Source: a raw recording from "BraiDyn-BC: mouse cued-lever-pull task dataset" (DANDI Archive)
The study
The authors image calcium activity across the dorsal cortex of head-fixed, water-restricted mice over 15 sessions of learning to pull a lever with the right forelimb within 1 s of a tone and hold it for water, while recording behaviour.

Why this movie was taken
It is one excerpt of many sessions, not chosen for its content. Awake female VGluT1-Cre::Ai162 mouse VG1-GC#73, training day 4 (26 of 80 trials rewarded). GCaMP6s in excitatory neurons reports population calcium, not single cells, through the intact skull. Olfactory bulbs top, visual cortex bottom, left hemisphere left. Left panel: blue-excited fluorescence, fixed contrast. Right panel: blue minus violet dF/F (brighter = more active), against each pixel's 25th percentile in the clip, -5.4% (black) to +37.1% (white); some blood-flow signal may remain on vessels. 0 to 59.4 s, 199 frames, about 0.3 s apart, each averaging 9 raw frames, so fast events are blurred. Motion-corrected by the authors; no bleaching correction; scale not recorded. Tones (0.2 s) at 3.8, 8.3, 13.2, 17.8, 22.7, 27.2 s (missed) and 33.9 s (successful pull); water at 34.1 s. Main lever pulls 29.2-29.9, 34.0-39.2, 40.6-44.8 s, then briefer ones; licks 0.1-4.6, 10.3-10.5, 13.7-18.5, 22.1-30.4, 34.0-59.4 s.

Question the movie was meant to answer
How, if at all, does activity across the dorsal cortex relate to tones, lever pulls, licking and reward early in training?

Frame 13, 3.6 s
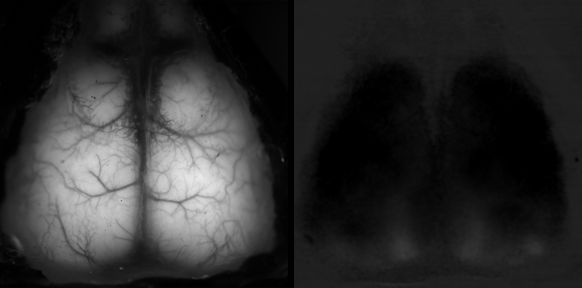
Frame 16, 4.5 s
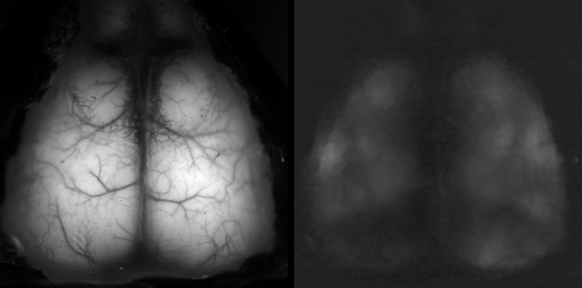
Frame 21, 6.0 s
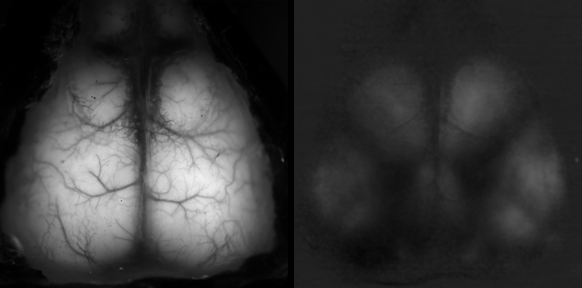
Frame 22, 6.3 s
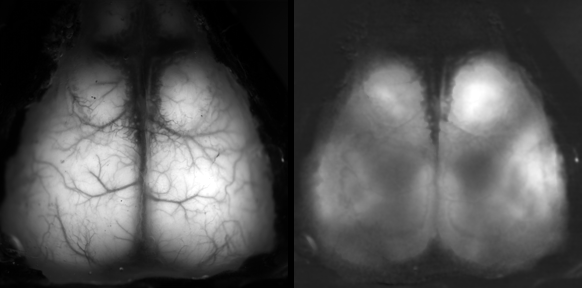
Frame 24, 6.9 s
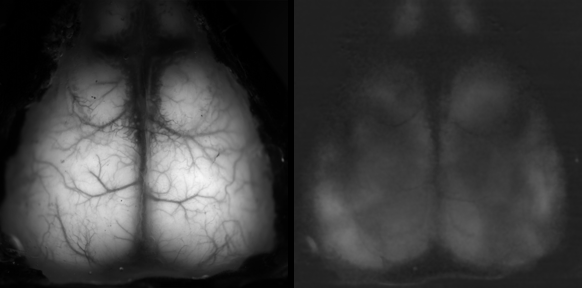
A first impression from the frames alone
Cortex is often in a trough just before the tone arrives. Seen in the frames and notes: most cortex is low or suppressed at 3.6 s (tone 3.8), 7.5-8.1 s (tone 8.3), 17.4 s (tone 17.8), 27.0 s (tone 27.2) and 33.6-33.9 s (tone 33.9), and at 21.9 s before a pre-tone rebound (tone 22.7). The 13.2 s tone is an exception. The missed tones come at nearly even 4.5-4.9 s intervals. Inference: the mouse may anticipate the tone by becoming still, a trial-start stillness rule may select quiet moments, or a cortical rhythm of about half the tone interval may happen to align. It matters because a rebound from a trough would mimic a tone-evoked rise.

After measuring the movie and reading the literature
Low brain activity before tones mostly follows stillness
In these short recordings mouse cortical activity was usually below its middle level just before a tone (25 of 30 tones), but it was about as low at other moments when the mouse had left the lever alone for a few seconds, as the task requires before each tone.

Two things limit this finding. The session-wide shuffle that would settle it cannot be run on 59 s excerpts, and in the pull-free stretch holding the main clip's six missed tones the trough is not significant (p=0.12).

Lows before tones are nevertheless visible. In the main clip 4 of 7 tones follow whole-cortex levels in the lowest 12% of frames, two follow middling levels and one, at 22.7 s, a raised level. The reader's exception was wrong: 13.2 s fits, 22.7 s does not. The low is frontal and parietal; visual cortex is spared in this clip. Over five awake movies 25 of 30 tones fall in the lower half of their clip and 13 of 30 in the lowest quarter. Four of four other awake movies lean the same way, one significantly; in rec_16131078 only 4 of 8 tones do. One anaesthetised movie shows no trough, with five stimuli.

Most of the pooled effect has an ordinary explanation. The tone comes 3-4 s after a trial and is put off by another 3-4 s if the mouse pulls. All 21 tones with an earlier pull in their clip come at least 3.4 s after it. Cortex is bright just after pulls (mean rank 0.63) and dim 2-4 s later (0.31-0.33). Those 21 tones sit at 0.34, while equally pull-free moments sit at 0.35 (p=0.34). Cortex also follows body movement in 5 of 5 awake movies.

A residue speaks against this being everything. For all 30 tones matching gives 0.32 v 0.37, p=0.03; dropping each clip's first tone gives p=0.09. The main movie gives p=0.016 matched, and its frontal residue after movement adjustment is p=0.007, uncorrected. Those come from tones without any preceding pull, where the rule cannot act. Anticipation is not excluded there; a quiet epoch and frequent lows (22 minima in 59 s) are simpler.

Could processing have made it? The lows are in the raw blue panel, without repeats or shifts. Nine-frame averaging blurs timing by 0.3 s but would not create lows. Excerpting matters: every awake clip starts 3.8-3.9 s before a tone, ranks depend on what else the clip holds, and the main result weakens to p=0.074 without its first tone.

The practical warning stands for this clip: rises after missed tones starting low (6.7%, 4 tones) do not exceed those from equally low no-tone frames (8.5%, 11 frames).

The nearest opened paper, PMC7758730, already enforces and analyses such a quiet period; PMC9671502 describes lever lockout and reduced movement before pulls. Little new remains. Cause is inferred, not tested.

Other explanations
1. Anticipation, with the mouse stilling itself for the tone: about 10% as a substantial extra. For: the main frontal residue (p=0.007 uncorrected); eligible-matched main p=0.016; movement below the clip median near 23 of 30 tones, which the lever rule would also favour; regular 4.5-4.9 s intervals. Against: the 21 gated tones show no excess (p=0.34); within-epoch p=0.12; the same mouse on day 13 is no stronger (p=0.12). The within-interval test (mean percentile 0.39, 30 tones) leans for it but cannot be separated from decay of earlier activity.
2. Chance alignment with a roughly 2 s fluctuation plus a quiet epoch: about 50% for the main clip's missed tones, low for the pooled effect. For: autocorrelation peaks at 2.1, 4.2, 6.0 s; 22 minima in 59 s; phase R=0.68, p about 0.04, 7 tones, with filter leakage. Against: rec_16130730 shows no phase locking (R=0.36, p=0.39).
3. Explicit body-stillness rule: about 3%. Methods passages give only the lever extension, and licking continues before several tones.
4. Imaging, subtraction or display artefact: about 3%. Raw blue has the same lows.

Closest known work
Nearest: PMC7758730 (opened). Widefield mouse task with an enforced wheel-still period before the stimulus, analysed to exclude ongoing movement; mean baseline fluorescence slightly lower before choice than miss trials. Same: no-movement gate and baseline measured within it. Different: visual wheel task, 3-6 Hz power, engagement. Left as new here: only a small worked example in this dataset.
PMC9671502 (opened): self-initiated lever pulls with 3 s lockout; body movement falls before pulls and calcium oscillations are attributed to recent repetitive pulls. Different: no tone.
PMC7142160 (abstract only): association cortex suppressed after a start cue, before touch; not before the cue.
PMC8285666 (abstract only): orofacial suppression evoked by a whisker cue, not pre-cue.

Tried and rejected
Visual-cortex trough in the main movie: not found (p=0.30), though visual rank is modestly low pooled over five movies (0.39 v 0.49, p=0.02). Phase locking: weak in main, absent in rec_16130730. Tone-evoked rise on missed trials beyond rebound: the four tones starting below zero rise 6.7% on average, against 8.5% from 11 equally low no-tone frames; 5 of 6 residuals lie within 1 control SD (4.4%), the exception being 22.7 s at +7.5%, which starts high. Session-wide averaging and 30 Hz movement matching: not possible with these files.

